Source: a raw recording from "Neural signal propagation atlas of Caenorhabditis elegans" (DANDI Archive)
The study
The authors activate head neurons one at a time with light in immobilized, awake C. elegans while imaging calcium across the head, to measure how activity passes between neurons and compare this with the anatomical wiring.

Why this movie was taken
It is one excerpt from one of 113 wild-type-background recordings (up to 40 min each, a mostly random neuron stimulated about every 30 s), not chosen for its content. The animal is worm 36, an L4 larva of strain AML462. Neurons express nuclear GCaMP6s (brighter when calcium rises) and the light-activated actuator GUR-3/PRDX-2. Small spots are neuronal nuclei; much larger blobs are probably not neurons. Left: fluorescence. Right: change from the first 7 s, orange up, blue down, saturating at ±100%, each frame averaged with the one before. A ring marks the two-photon laser's aim from 3 s before a pulse and turns red during it: ASHL at 7.7–8.2 s, an unidentified neuron at 38.5–39.0 s. Each frame is a maximum projection of about 25 planes, so depth is lost; 2 volumes/s, 0–58.99 s. Motion and bleaching are uncorrected: movement gives paired orange and blue edges, and a flash only during a pulse can be laser artefact. Scale not recorded; the view may be rotated or mirrored.

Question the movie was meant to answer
Does calcium change in the targeted neuron or in other neurons around each pulse, and if so where, when and in which direction?

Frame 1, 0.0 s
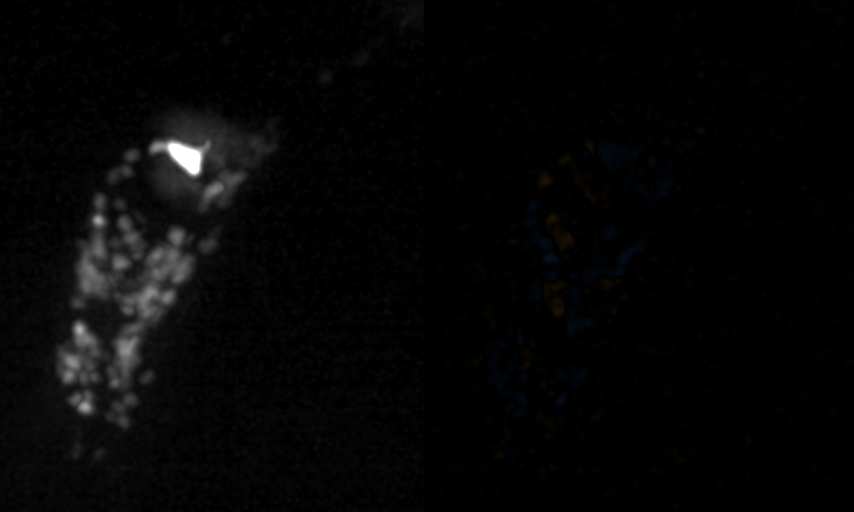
The head nervous system of this worm is at rest before stimulation. Its neurons are packed in ganglia around the pharynx, and each spot is a nucleus whose GCaMP6s brightness follows that cell's calcium. The gap between the two main groups probably holds the nerve ring, the neuropil where these neurons synapse, which a nuclear label leaves dark. The very bright large body is not a neuron; it may be a coelomocyte carrying a GFP marker, which would put the nose at the opposite end.

Most C. elegans neurons signal with graded voltage changes, passed on through chemical synapses, gap junctions and diffusible neuropeptides. The experiment will excite one cell through GUR-3/PRDX-2 and ask which others follow. The first target, ASHL, is a nociceptor; in other work it is largely glutamatergic and drives command interneurons such as AVA to produce reversals. Here the animal is immobilized, so calcium must stand in for behaviour.

Nuclei already differ in brightness, but that mixes expression, depth overlap and resting calcium. Only weak, scattered increases and decreases appear relative to the first 7 s, some side by side as small movement would give. No neuron shows a strong, isolated calcium change, although mild spontaneous activity cannot be excluded.

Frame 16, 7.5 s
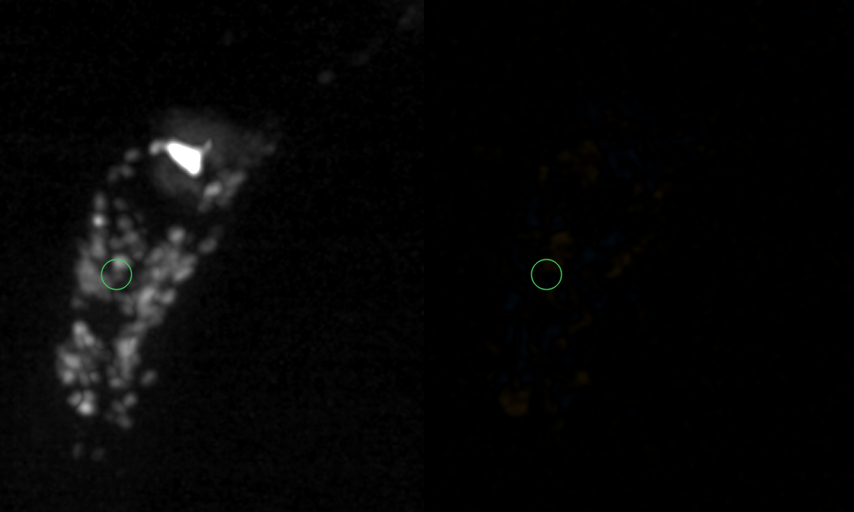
The head neurons stay at their resting calcium level through the whole pre-stimulus period, and ASHL has not yet been excited: the ring marks the aim, but the pulse starts only at 7.7 s. The aimed spot lies in the ganglion group on the bright body's side of the probable nerve ring, close to the gap. ASH cell bodies are known to sit in the lateral ganglia just behind the ring, so this supports the suggested head orientation. The nuclei there are dim to moderate and steady, as expected if ASHL is quiet without a noxious stimulus, although overlapping depths prevent a clean reading of that one cell.

A few nuclei near the probable nose end read slightly below baseline at 5–6 s and slightly above it at 7.5 s. This could be weak spontaneous activity in sensory or motor neurons, or slight movement; it is no larger than the flicker elsewhere. Any later response must exceed this variation.

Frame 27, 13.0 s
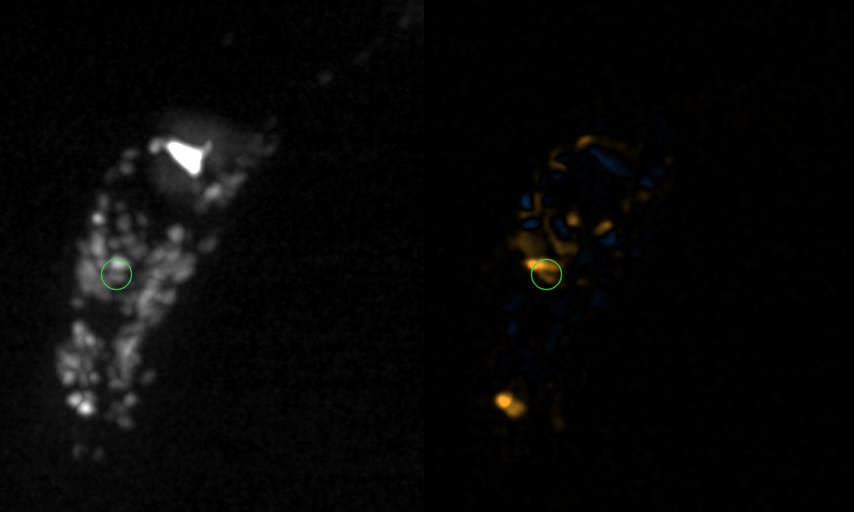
ASHL's pulse is followed by a delayed, sustained calcium rise in a few neurons, but the first to respond is not the one at the centre of the aim. The light itself gives a flash of one sweep at 8.0 s, and nothing of it remains at 8.5 s. From 9.0 s two nuclei brighten: one near the probable nose, and a dim one just outside the aim, toward the nearer flank. The nose-end nucleus peaks at 10–10.5 s, about three times its resting brightness, and has eased slightly by 13 s, when its neighbour is also raised. The nucleus beside the aim reaches a similar ratio by 11.5 s and holds it.

Two nuclei within the aim, better candidates for ASHL, begin to brighten only at 11–13 s and reach about one and a half times rest. Their lag would suit GUR-3/PRDX-2 signalling plus slow nuclear calcium reporting.

This order does not show that ASHL drove the others. ASHL may have released transmitter or peptide before its own nuclear signal became visible, the laser may have reached its neighbour, or the early cells may have been spontaneously active. Paired gains and losses farther back indicate slight movement rather than inhibition.

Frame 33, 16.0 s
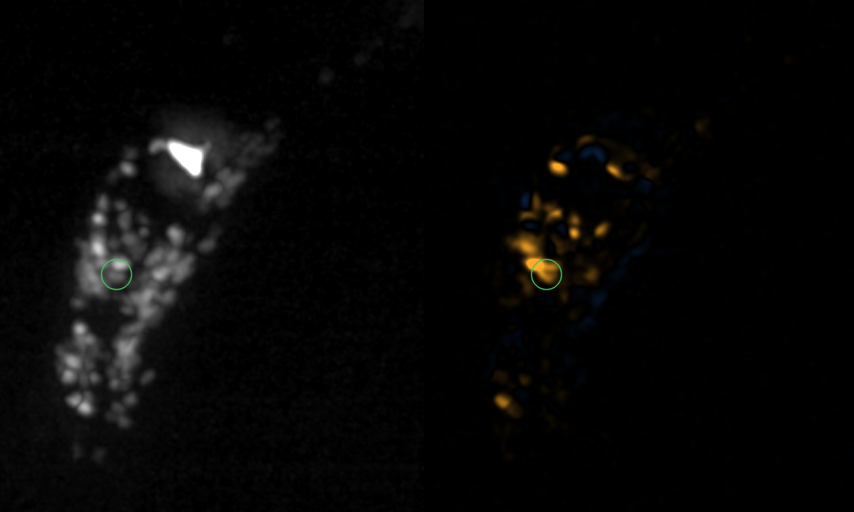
The calcium response is now separating in time: the nose-end neuron is recovering while activity around the ASHL aim persists and widens. The nose-end nucleus falls from about two and a half times rest at 13 s to less than twice at 16 s, and its neighbour weakens too. Calcium entry there has probably fallen, letting pumps and buffers win, with GCaMP6s slowing the visible decay.

The early nucleus just outside the aim stays above three times rest, and the two nuclei within the aim continue to climb, to about twice rest. A further nucleus, next to the early one along the same flank, rises steadily from about 1.4 to more than 2 times rest. This group is probably still being driven, by lingering GUR-3/PRDX-2 signalling or by circuit feedback.

Between the aim and the bright body, a small, previously very dim nucleus becomes distinct from about 14–15 s, and another beside the bright body starts to climb at about 15 s. Such a late spread, 6–8 s after the pulse, would fit polysynaptic or peptide signalling, but also spontaneous network activity. Losses along the opposite flank suggest the head shifted slightly, so the weaker increases are uncertain and no inhibition is established.

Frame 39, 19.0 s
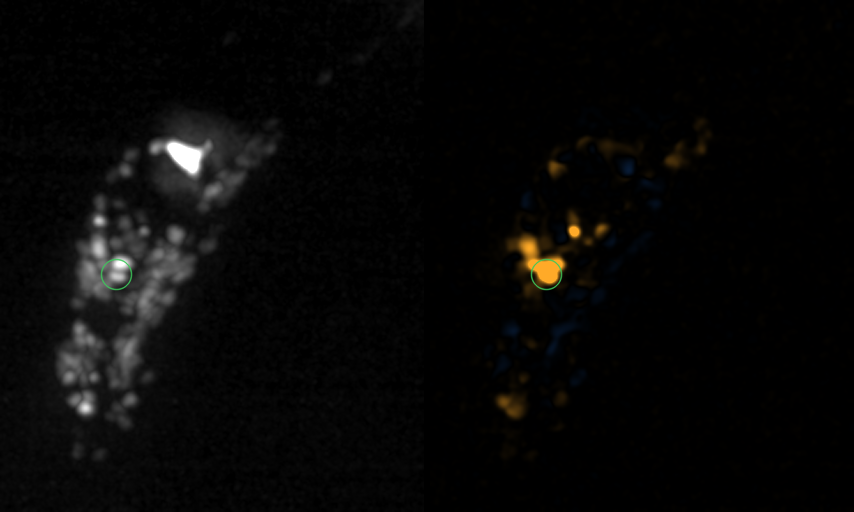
Calcium is now concentrating in the two neurons within the ASHL aim, while the flank group beside them stays active and the nose-end neuron continues to recover. The nucleus nearest the centre of the aim climbs from about twice to about four times its resting brightness between 16 and 19 s, and the brighter nucleus at the aim's inner rim also strengthens to about two and a half times. Either could be ASHL; both lag the neighbour just outside the aim. A continuing climb 10 s after a half-second pulse is not simple GCaMP6s lag: calcium entry must still exceed removal, perhaps through persistent GUR-3/PRDX-2 signalling, recurrent synaptic or gap-junction input, or voltage-gated calcium channels reinforcing depolarization. An unrelated spontaneous event cannot be excluded.

The small nucleus toward the bright body strengthens to about five times its very dim rest, so it may share this drive. The nucleus beside the bright body reaches about twice rest, with flicker from movement on top. Along the row that trails past the bright body, several dim nuclei also begin to rise from about 16 s, to one and a half to two times rest. If this row is ventral ganglion or cord, motor neurons may be weakly engaged.

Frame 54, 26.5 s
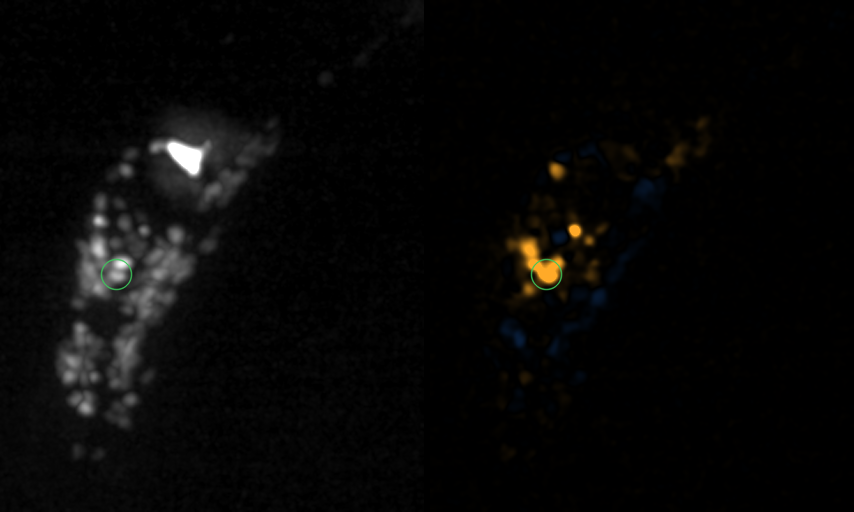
The neurons at the ASHL aim have settled into a sustained high-calcium state, while the nose-end neuron has completed a transient. The nucleus nearest the aim's centre peaks at about four times rest around 20–22 s and is still above three times at 26.5 s, almost 19 s after the pulse. The rim nucleus and the flank nucleus beside the group hold about two and a half times rest, and the small nucleus toward the bright body about five times. Calcium entry probably still nearly balances removal, through lingering GUR-3/PRDX-2 signalling, recurrent input or a depolarized plateau. GCaMP6s decay alone should be faster.

The nose-end neuron falls nearly to baseline, although it shares the slow reporter, so the difference probably lies in the cells' own drive. The nucleus beside the bright body stays about twice rest on average, its flicker coming from movement, and the trailing flank row remains modestly raised.

A few nuclei are losing signal. The clearest, on the nose side of the probable nerve ring, starts to fall at about 19 s and by 26.5 s has lost roughly 40%, while its neighbours stay level. Bleaching would dim them all, so lowered tonic calcium is plausible. A depth shift confined to this cell is not excluded, and its late start gives no direct link to the pulse.

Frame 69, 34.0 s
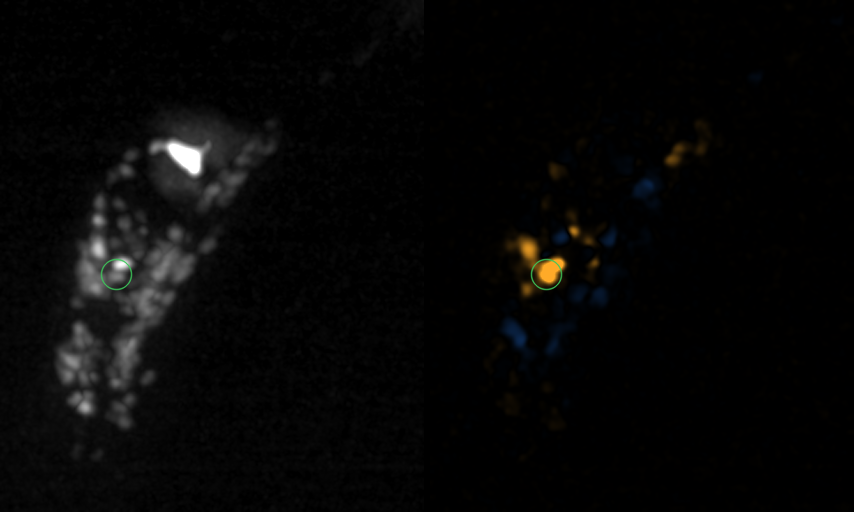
The neurons raised after the ASHL pulse are now recovering at different rates, and no new cell has joined them. The early responder just outside the aim decays most clearly, from nearly three times rest to about two, and the small nucleus toward the bright body falls from about five times rest to about three and a half. Both decays are smooth, which supports real calcium transients in which removal now exceeds entry. The two nuclei within the aim hardly change, at about three and two and a half times rest 26 s after the pulse, so a stronger residual drive or slower clearance keeps them high; which one is ASHL remains unresolved. The neighbouring flank nucleus weakens only slightly.

The decline on the nose side of the probable nerve ring continues to less than half of the starting brightness. Losses of about 40–50% have also built up in a nucleus near the bright body and in a small one behind the ASHL group. Most other nuclei remain at their starting level, so this is not bleaching. Lowered tonic calcium in a few neurons fits best, perhaps from inhibition or withdrawn excitation, though a local depth change could imitate it. The network therefore meets the next pulse with ASHL-region activity still raised.

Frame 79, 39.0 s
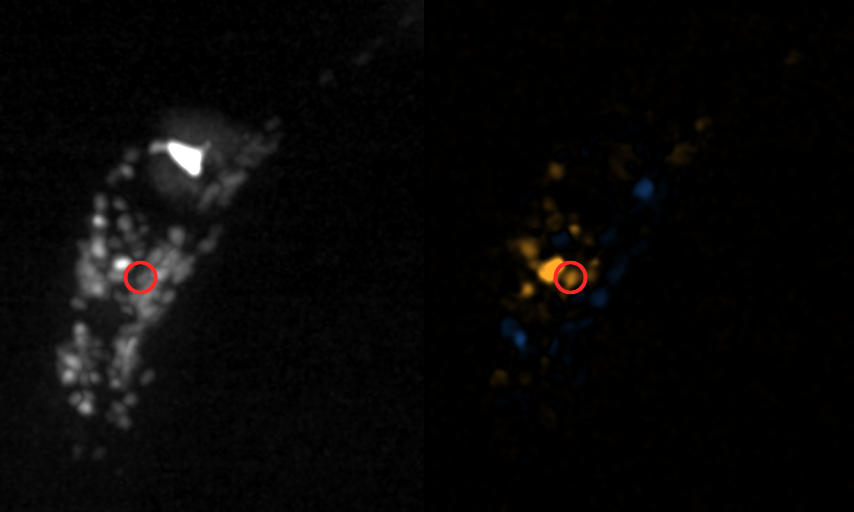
The second target starts from its resting calcium level, even though it sits right beside the neurons still active after the ASHL pulse. From 35.5 to 38 s its aim shows no change from baseline, so the earlier activity had not visibly recruited this neuron. In the sweeps that overlap the pulse, at 38.5 and 39.0 s, the aim brightens up to about twofold, and a nucleus nearby flashes too. The rise is largest in the first sweep and already smaller in the second. The ASHL pulse gave a similar flash that vanished within one sweep, so this is probably light from the laser rather than calcium entry; only a rise that outlasts the pulse would show that GUR-3/PRDX-2 signalling has excited the cell.

The two neurons within the ASHL aim stay far above baseline, 31 s after their pulse, so their recovery is very slow. The early responder beside them and the neighbouring flank nucleus continue to weaken, both now below twice rest. The nose-side nucleus that has been losing signal reaches about 40% of its starting level and shows no sign of recovery.

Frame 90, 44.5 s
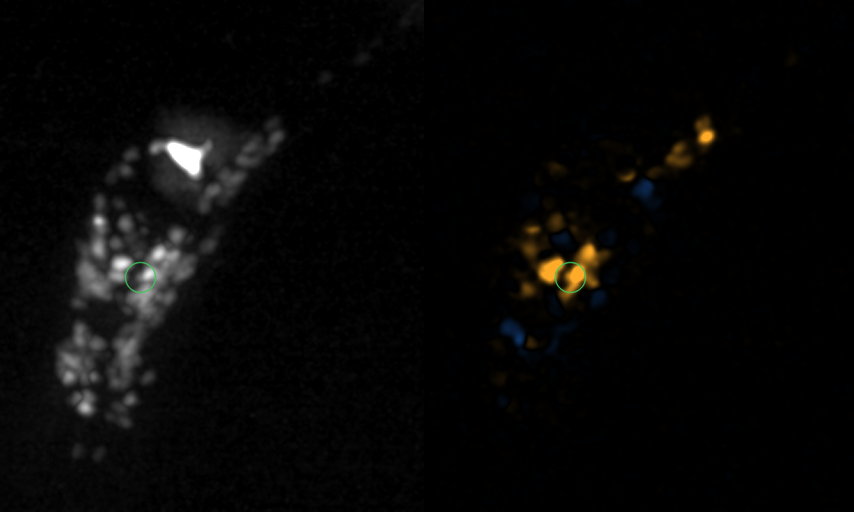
The second pulse is followed first by a calcium rise at its own target, and then by a wider one. The laser flash is gone by 39.5 s. A real increase then begins inside the aim at about 40.0 s, roughly 1 s after the light ends, and holds near 1.6 times rest from 41 to 42.5 s with its immediate neighbours still quiet until 41.5 s. This local lead fits direct excitation of the targeted neuron through GUR-3/PRDX-2.

From 41.5 to 43.5 s several other neurons follow: nuclei on the side away from the ASHL aim, and one on the far flank beyond the ASHL group, which doubles. Far behind the bright body, an end nucleus of the flank row climbs from 41.5 s to nearly seven times its dim rest by 44.5–45 s. Such a nearly simultaneous rise in distant cells probably reflects a shared network drive, through synapses, gap junctions or peptides, or a spontaneous change of state. If the row is ventral ganglion or cord, motor neurons may be joining a motor command; in other work AVA, AIB and RIM are active together in reversals (PMC8570696).

The bright nucleus within the ASHL aim dips at 43 s and partly returns. Its flicker matches that of distant nuclei, so movement explains the dip better than inhibition.

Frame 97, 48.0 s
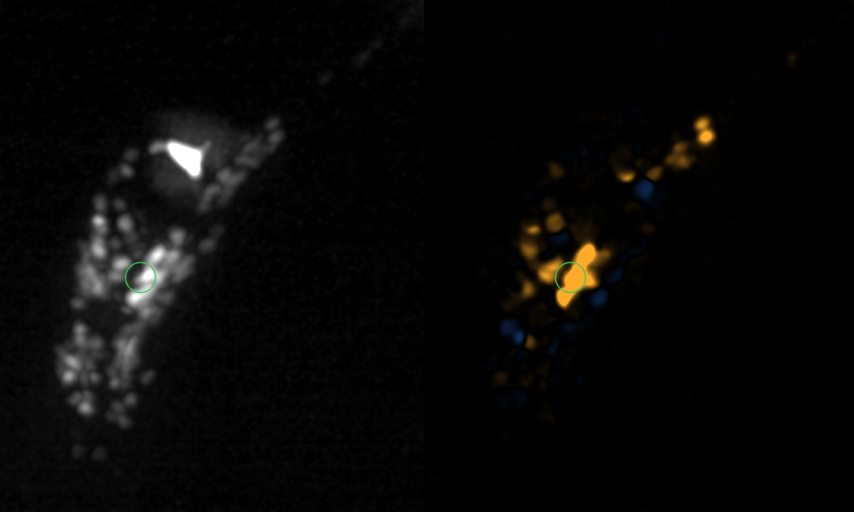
The neurons around the second aim now pass into a stronger, shared calcium rise, 8–9 s after their pulse. Signal in the aim grows from about three to about five times rest. Its neighbour toward the bright body climbs from about two to nearly three times, after a dip at 45.5 s that is probably movement, and one on the nose side brightens sharply at 47.5 s, to almost four times. This second step is too late to be direct excitation alone; recurrent synapses, gap junctions or a spontaneous network state probably sustain it.

The recruitment reaches beyond this cluster. The far-flank nucleus beyond the ASHL group stays at about twice rest, and the flank nucleus next to that group, which had been recovering, starts to rise again. In the trailing row, the end nucleus levels off at about seven times rest and its immediate neighbour strengthens to more than four times, which would fit motor neurons being recruited in sequence.

The two nuclei within the ASHL aim stay raised. The brighter one dims at 48 s, but the drop is too abrupt for GCaMP6s decay and its flicker is shared with distant nuclei, so movement contributes most. There is no sign of reciprocal inhibition.

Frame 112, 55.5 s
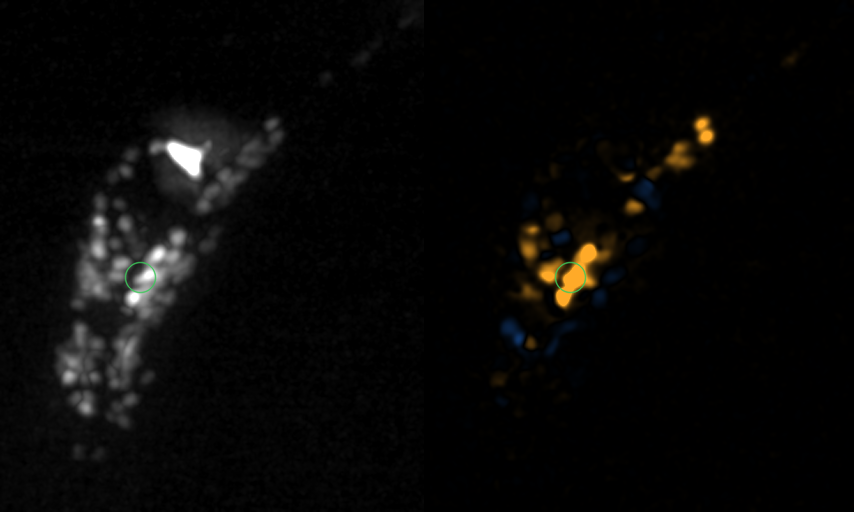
The second response has become a sustained, shared calcium plateau. The nuclei in the second aim, toward the bright body and on the nose side all stay far above baseline through 55.5 s, about 16 s after the pulse. The aim itself has eased slightly from its maximum near 48–50 s, from about five to about four and a half times rest, while the other two hold near three and four times. Continued calcium entry, through recurrent or gap-junction input, voltage-gated channels or lingering GUR-3/PRDX-2 signalling, would explain this better than reporter decay.

The end nucleus of the flank row holds at about seven times rest and its neighbour stays near five, which would fit motor neurons kept in one state, although their identity is unconfirmed. On the far side, the nucleus that doubled keeps its level, and the flank nucleus beside the ASHL group continues its second rise, to about twice rest.

Between the row and the second aim, another nucleus strengthens unevenly, from about one and a half times rest near 49 s to more than twice at 55.5 s, and could be a late recruit. The two ASHL-aim neurons remain above baseline with shared movement flicker. The nose-side nucleus that lost signal stays near 40% of its starting level, a lasting decrease whose cause is unknown.

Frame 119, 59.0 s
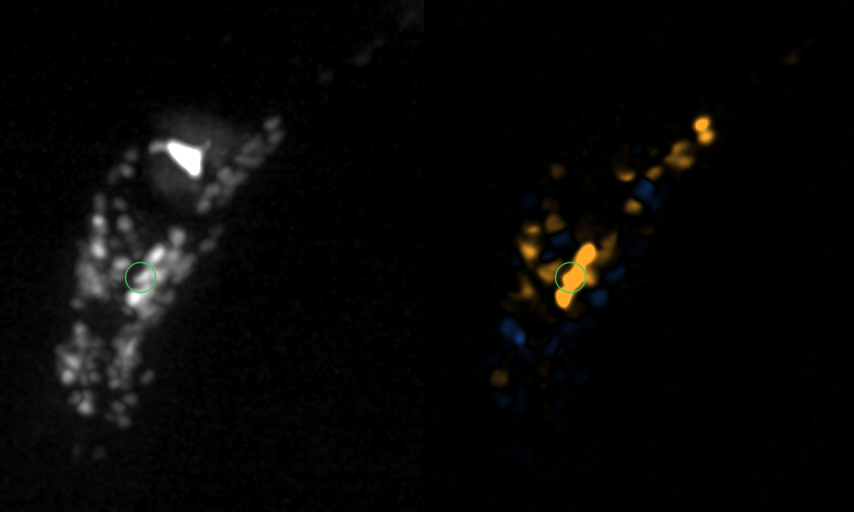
The neurons around the second aim hold their shared high-calcium state to the end of the excerpt, about 20 s after the pulse, and no new cell clearly joins. The three nuclei in and beside the aim stay about three to four times rest. In the flank row the end nucleus holds near seven times rest while its neighbour is still climbing, to about six, and the late recruit between row and aim stays above twice. The far-side nuclei beyond the ASHL group also remain at about twice rest. Calcium entry probably still matches removal, through network drive or persistent GUR-3/PRDX-2 signalling.

The two ASHL-aim neurons remain about two and a half and nearly two times rest. Their dips at 56 and 59 s match flicker in distant nuclei, so they reflect movement rather than opposing activity. The nose-side nucleus stays near 40% of its starting brightness while most nuclei are unchanged, so bleaching does not explain it; lowered tonic calcium is likely, but inhibition is not proven.

Overall, each pulse was followed by delayed, lasting calcium increases at or beside its target, and in some more distant neurons. With one trial per target, spontaneous activity cannot be excluded as their source.

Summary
C. elegans head neurons signal with graded voltage changes, passed on through synapses, gap junctions and neuropeptides; nuclear GCaMP6s reports the resulting calcium slowly. The network was near rest until the ASHL pulse (7.7–8.2 s). From 9.0 s, calcium rose in a nose-end neuron and in one just outside the aim. The nose-end neuron peaked at 10–10.5 s, about three times rest, and was almost at baseline by 26.5 s. Two nuclei within the aim rose from 11–13 s, the central one reaching about four times rest at 20–22 s and still about three at 34 s, so calcium entry probably outlasted the light. A few neurons instead lost signal slowly.

After the second pulse (38.5–39.0 s), the aimed site rose alone from about 40.0 s. From 41.5 s neighbours, a far-flank nucleus and the trailing flank row, possibly motor neurons, followed. By 48 s the cluster shared high calcium, and it stayed high to 59 s. The ASHL-aim nuclei declined slowly but were still about two times rest or more at the end; their abrupt dips were movement.

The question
The movie answers this largely, but without proving cause. Calcium increased at or beside both targets, outlasting each pulse. For ASHL, the neighbour outside the aim and the nose-end cell rose first (9.0 s) and the aimed nuclei later, persisting through 16.0 and 34.0 s; which nucleus is ASHL is unresolved. For the second target, the 38.5–39.0 s brightening was probably laser light, gone by 39.5 s; the lasting rise began about 1 s after the pulse ended and is clear at 44.5 and 59.0 s. Other neurons also rose: the nose-end cell, a flank nucleus beside the ASHL group, the second aim's neighbours, and the flank row. Most of that row was already modestly raised after about 16 s, but its end nucleus went from about 1.4 to seven times rest only after 41.5 s. Decreases also occurred: one nose-side nucleus fell by about 60% between 19 and 40 s and a few others by 30–50%, while the median nucleus did not change. This excludes general bleaching but does not establish inhibition. One trial per target cannot exclude spontaneous activity.

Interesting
First, the nose-end neuron showed a transient while neurons at the ASHL aim held a plateau. Their drive or calcium handling may differ. I am confident of the difference, not its cause. Repeated trials with tracked, identified nuclei, in wild type and in unc-31 mutants (impaired dense-core vesicle release), would test whether peptides sustain the plateau.

Second, the second target rose alone for about 1.5 s before distant neurons joined within some 2 s and held a plateau. This could be one excited neuron tipping the network into a motor state; in other work AVA, AIB and RIM are active together in reversals (PMC8570696). The order is clear; the state and its coupling are guesses. Sham pulses would measure how often it arises spontaneously, and innexin mutants would test gap junctions.

Third, one nose-side neuron lost most of its signal over 20 s and never recovered, while its neighbours stayed level. It may be a tonically active cell that was inhibited or lost its drive. I am fairly confident of the loss, less so that it is calcium, because depth was projected away. Three-dimensional tracking against a calcium-independent marker, with NeuroPAL identification over many trials, would show whether it follows ASHL excitation.

